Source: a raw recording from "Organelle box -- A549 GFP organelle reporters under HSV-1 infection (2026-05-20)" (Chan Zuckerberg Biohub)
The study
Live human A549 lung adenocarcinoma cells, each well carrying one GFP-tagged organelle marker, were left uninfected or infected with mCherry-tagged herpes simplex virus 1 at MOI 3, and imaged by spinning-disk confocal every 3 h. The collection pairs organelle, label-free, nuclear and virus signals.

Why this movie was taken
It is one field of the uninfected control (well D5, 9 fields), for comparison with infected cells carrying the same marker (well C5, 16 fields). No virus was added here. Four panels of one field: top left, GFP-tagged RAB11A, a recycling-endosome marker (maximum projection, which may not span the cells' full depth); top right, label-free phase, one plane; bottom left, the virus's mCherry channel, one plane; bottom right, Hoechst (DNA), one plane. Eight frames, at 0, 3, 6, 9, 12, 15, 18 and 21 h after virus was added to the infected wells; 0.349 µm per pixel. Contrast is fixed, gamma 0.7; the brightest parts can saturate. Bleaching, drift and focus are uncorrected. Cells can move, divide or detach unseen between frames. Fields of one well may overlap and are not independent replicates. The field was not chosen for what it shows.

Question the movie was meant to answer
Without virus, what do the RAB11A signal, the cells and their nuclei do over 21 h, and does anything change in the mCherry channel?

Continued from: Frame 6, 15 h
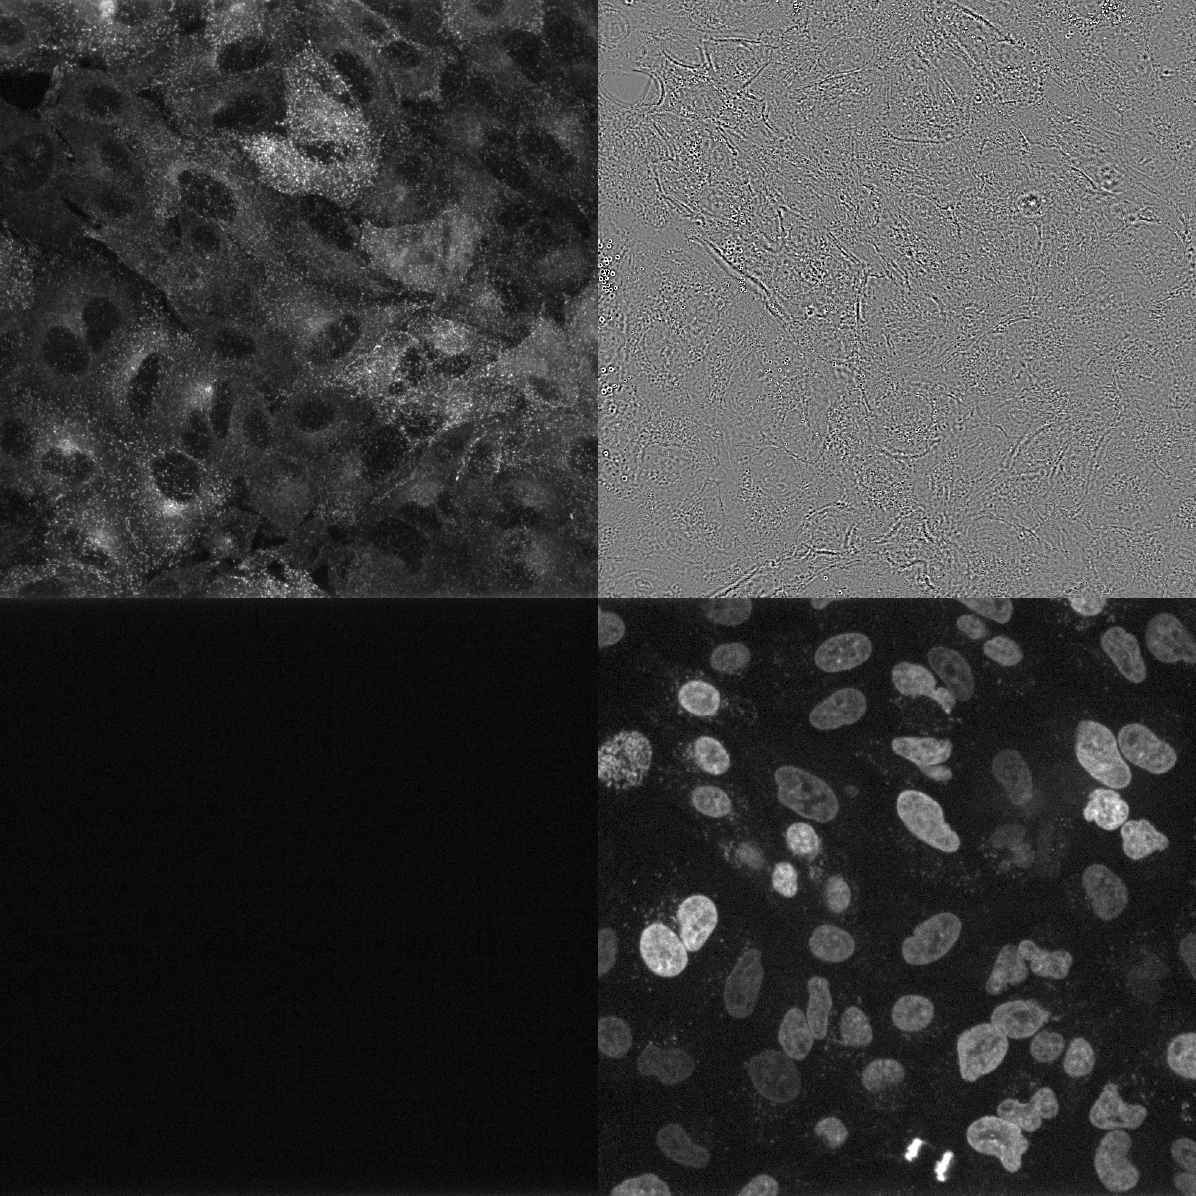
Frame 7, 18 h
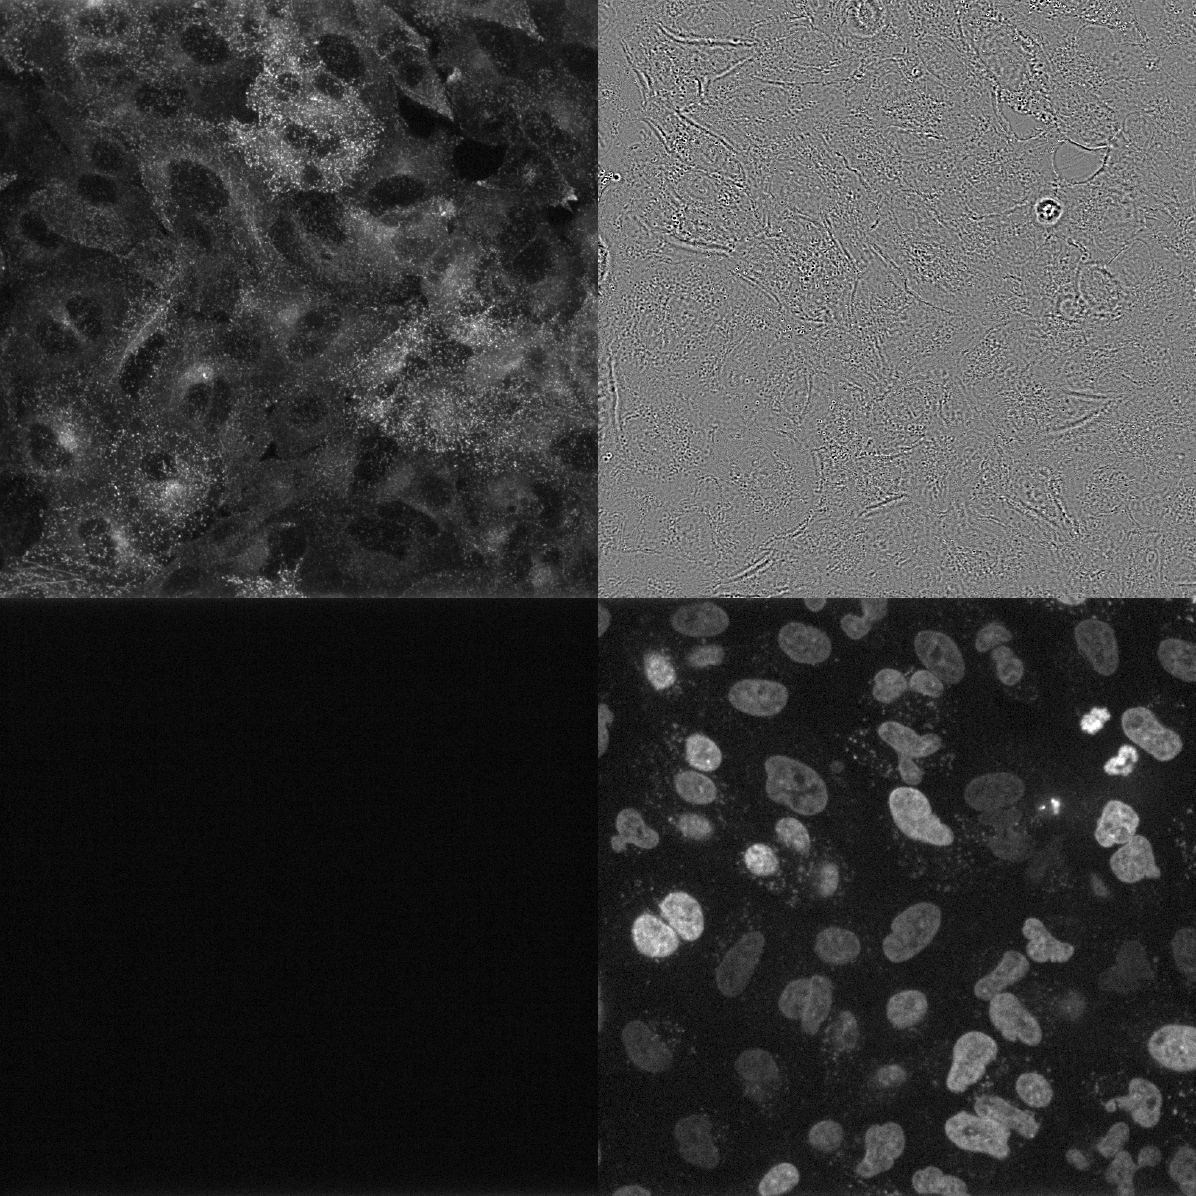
The cells are still cycling near confluence, and recycling endosomes again mark the ends of a dividing cell. Near the open-side clefts' opposite margin, a large nucleus has been replaced by two compact, irregular chromatin masses, probably late telophase. A RAB11A focus lies on the outer side of each mass, one large and radiating and one small, as expected of endosomes around spindle-pole centrosomes. New gaps in the sheet lie beside them, probably left as the dividing cell rounded and withdrew, or as neighbours pulled apart. The earlier bay and cleft, by contrast, appear closed.

The anaphase plates have probably become two decondensed, lobed nuclei within 3 h, and the clumped pair has smoothed, supporting my reading of nuclei reopening. The prophase nucleus is gone; a lobed nucleus nearby may be a daughter.

In the upper bright RAB11A cell or cells, one irregular nucleus is now probably two touching bodies, while the other keeps a narrowly attached lobe. That persistence makes brief squeezing less likely, but missegregation remains unproven. RAB11A puncta surround these nuclei. Juxtanuclear clusters persist elsewhere, and a bright focus has formed between the two large, Hoechst-bright nuclei near the opposite margin.

The rounded remnant again shows bright Hoechst fragments, as expected for dead-cell DNA moving through focus. mCherry stays empty.

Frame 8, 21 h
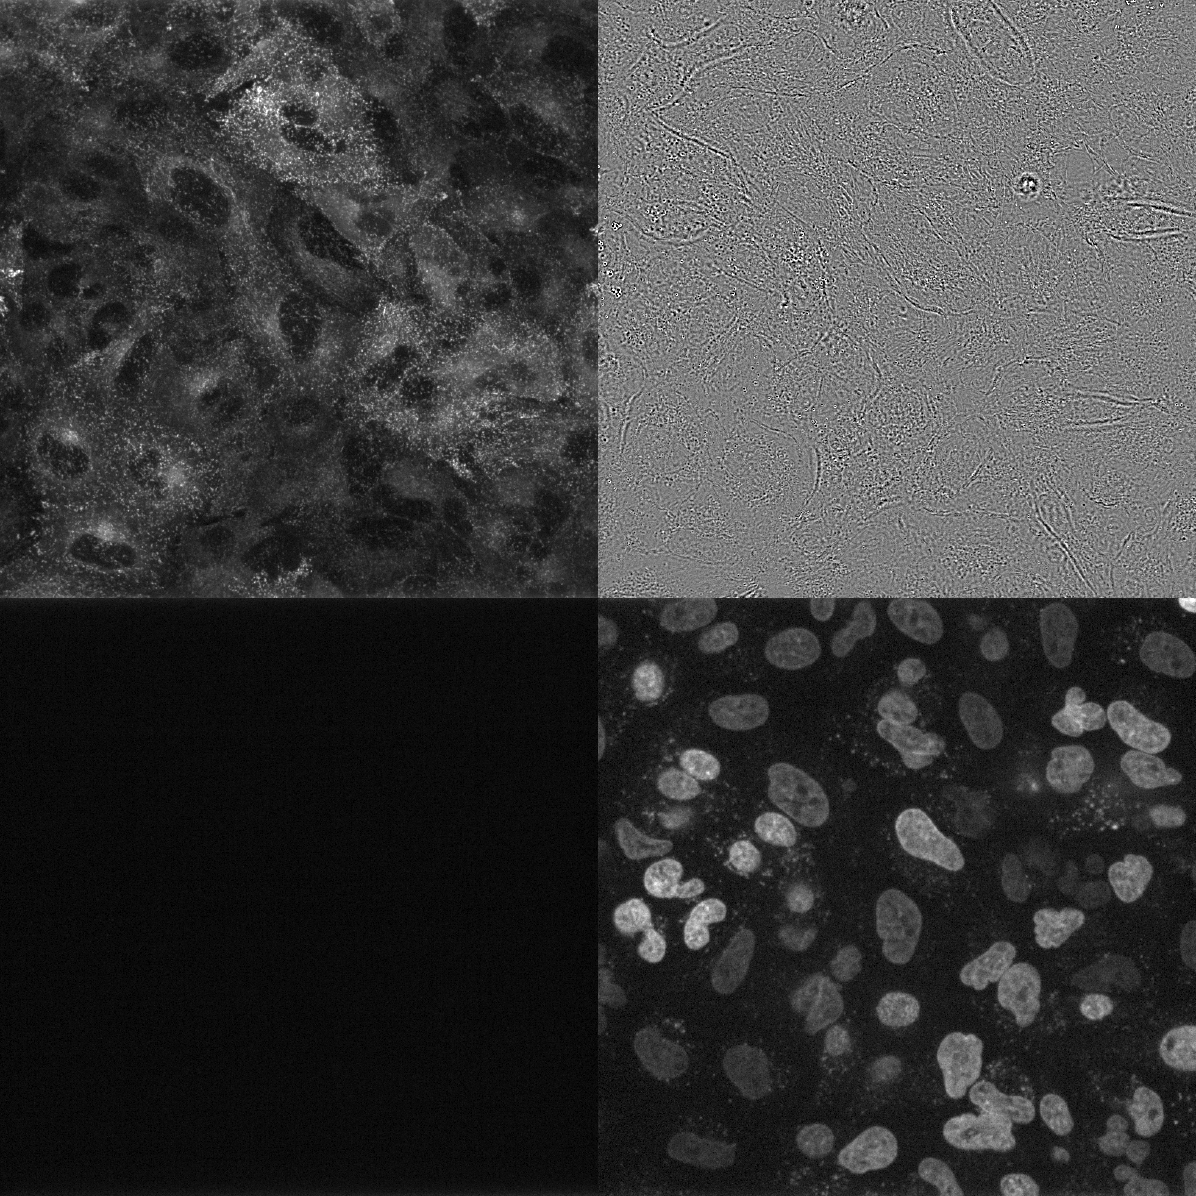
The cells are still dividing in a closed sheet. The late-telophase masses are gone, and decondensed interphase nuclei lie in their place: one multilobed, the other probably the rounder nucleus beside it, though a tailed nucleus nearby could be the second daughter. This supports the telophase reading. Neighbouring or daughter cells have resealed the gaps beside them, probably by respreading.

The large, Hoechst-bright pair has been replaced by about three bright, bilobed or bent nuclei, and the RAB11A focus that lay between the pair is gone. That shared focus suggested one binucleate cell. If so, it probably divided unseen, perhaps on a multipolar spindle built from extra centrosomes, which would explain the odd number and shapes. The three nuclei together carry about the pair's DNA signal. Two separate divisions or interphase lobulation remain possible. RAB11 endosomes may have dispersed and not yet regathered. The dimmer parallel pair, by contrast, is now one creased or overlapping profile and keeps its RAB11A cluster. Other cells keep juxtanuclear clusters, and the bright cells stay punctate.

The remnant's Hoechst has blurred again, a focus effect. mCherry stayed empty throughout, so RAB11A dispersal and regrouping, nuclear reshaping and probably occasional death all occur here without virus.

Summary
RAB11A marks recycling endosomes, which return internalised receptors to the surface and often gather near the centrosome. In this uninfected A549 island, that system kept running as the cells spread and divided. At 0 h about 25% of the field was open; this fell to 5% by 9 h and below 1% by 15 h. Gaps beside a dividing cell at 18 h had resealed by 21 h. Movement through the drifting field also contributed.

One cell was probably finishing division at 0 h. Chromosome plates showed anaphase or telophase at 6 and 15 h, and a probable late telophase followed at 18 h. Each pair was replaced by open interphase nuclei by the next frame. Other divisions are inferred from paired nuclei. RAB11A remained punctate while juxtanuclear clusters formed, persisted or dispersed, and in two dividing cells (6 and 18 h) it formed a focus at each pole.

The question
Without virus, RAB11A stayed punctate over a diffuse pool from 0 to 21 h. Its clusters rearranged cell by cell, with no visible field-wide collapse or redistribution. Its mean over cell-covered area stayed within about 10% of the 0 h value, and expression stayed uneven. Cells closed the sheet between 0 and 15 h and kept dividing, so nuclei multiplied and changed shape. One rounded remnant showed bright DNA fragments at 3, 12 and 18 h, probably from a dead cell. The mCherry channel showed no change in any frame. In one infected field with the same marker, mCherry appeared by 6 h and rose strongly while cells retracted. Two other uninfected fields of this well closed their gaps and stayed empty of mCherry, as here.

The movie answers the descriptive question clearly for this field. It only partly serves as the control: one field, 3 h sampling, bleaching and single-plane nuclei leave rates and subtle intensity changes unresolved.

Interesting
1. A cell at 0 h holds two touching Hoechst-bright nuclei within what looks like one outline. Their combined area grows from about 275 to 460 µm² by 15 h, a RAB11A focus lies between them at 18 h, and about three bent or bilobed nuclei with a similar total DNA signal replace them by 21 h. A binucleate cell may have divided on a multipolar spindle. Confidence is low to moderate, because two ordinary divisions could overlap. Imaging labelled centrosomes and membrane every 5 min would test it.

2. RAB11A foci lie on the outer, polar side of both chromatin masses at 6 and 18 h, but not visibly at the 15 h anaphase plates. Recycling endosomes may gather at spindle poles as chromosomes part, as the RAB11 effector FIP3 does in HeLa cells (PMC3310825). Confidence is moderate for the position and low for timing. A centrosome marker with fast imaging, and dynein inhibition, would test this. A compact RAB11A spot that grew from 3 to 9 h is separate: it lay in one cell, then over another's nucleus, so it may be an aggregate.

3. Both irregular nuclei of the upper bright cell carried lobes at 12 and 15 h, one on a DNA-stained neck at 12 h. A chromosome bridge or lagging chromosomes could cause this. Confidence is low, since nuclei here are often lobed. Fast H2B imaging followed by lamin and centromere staining would distinguish missegregation from lobulation.

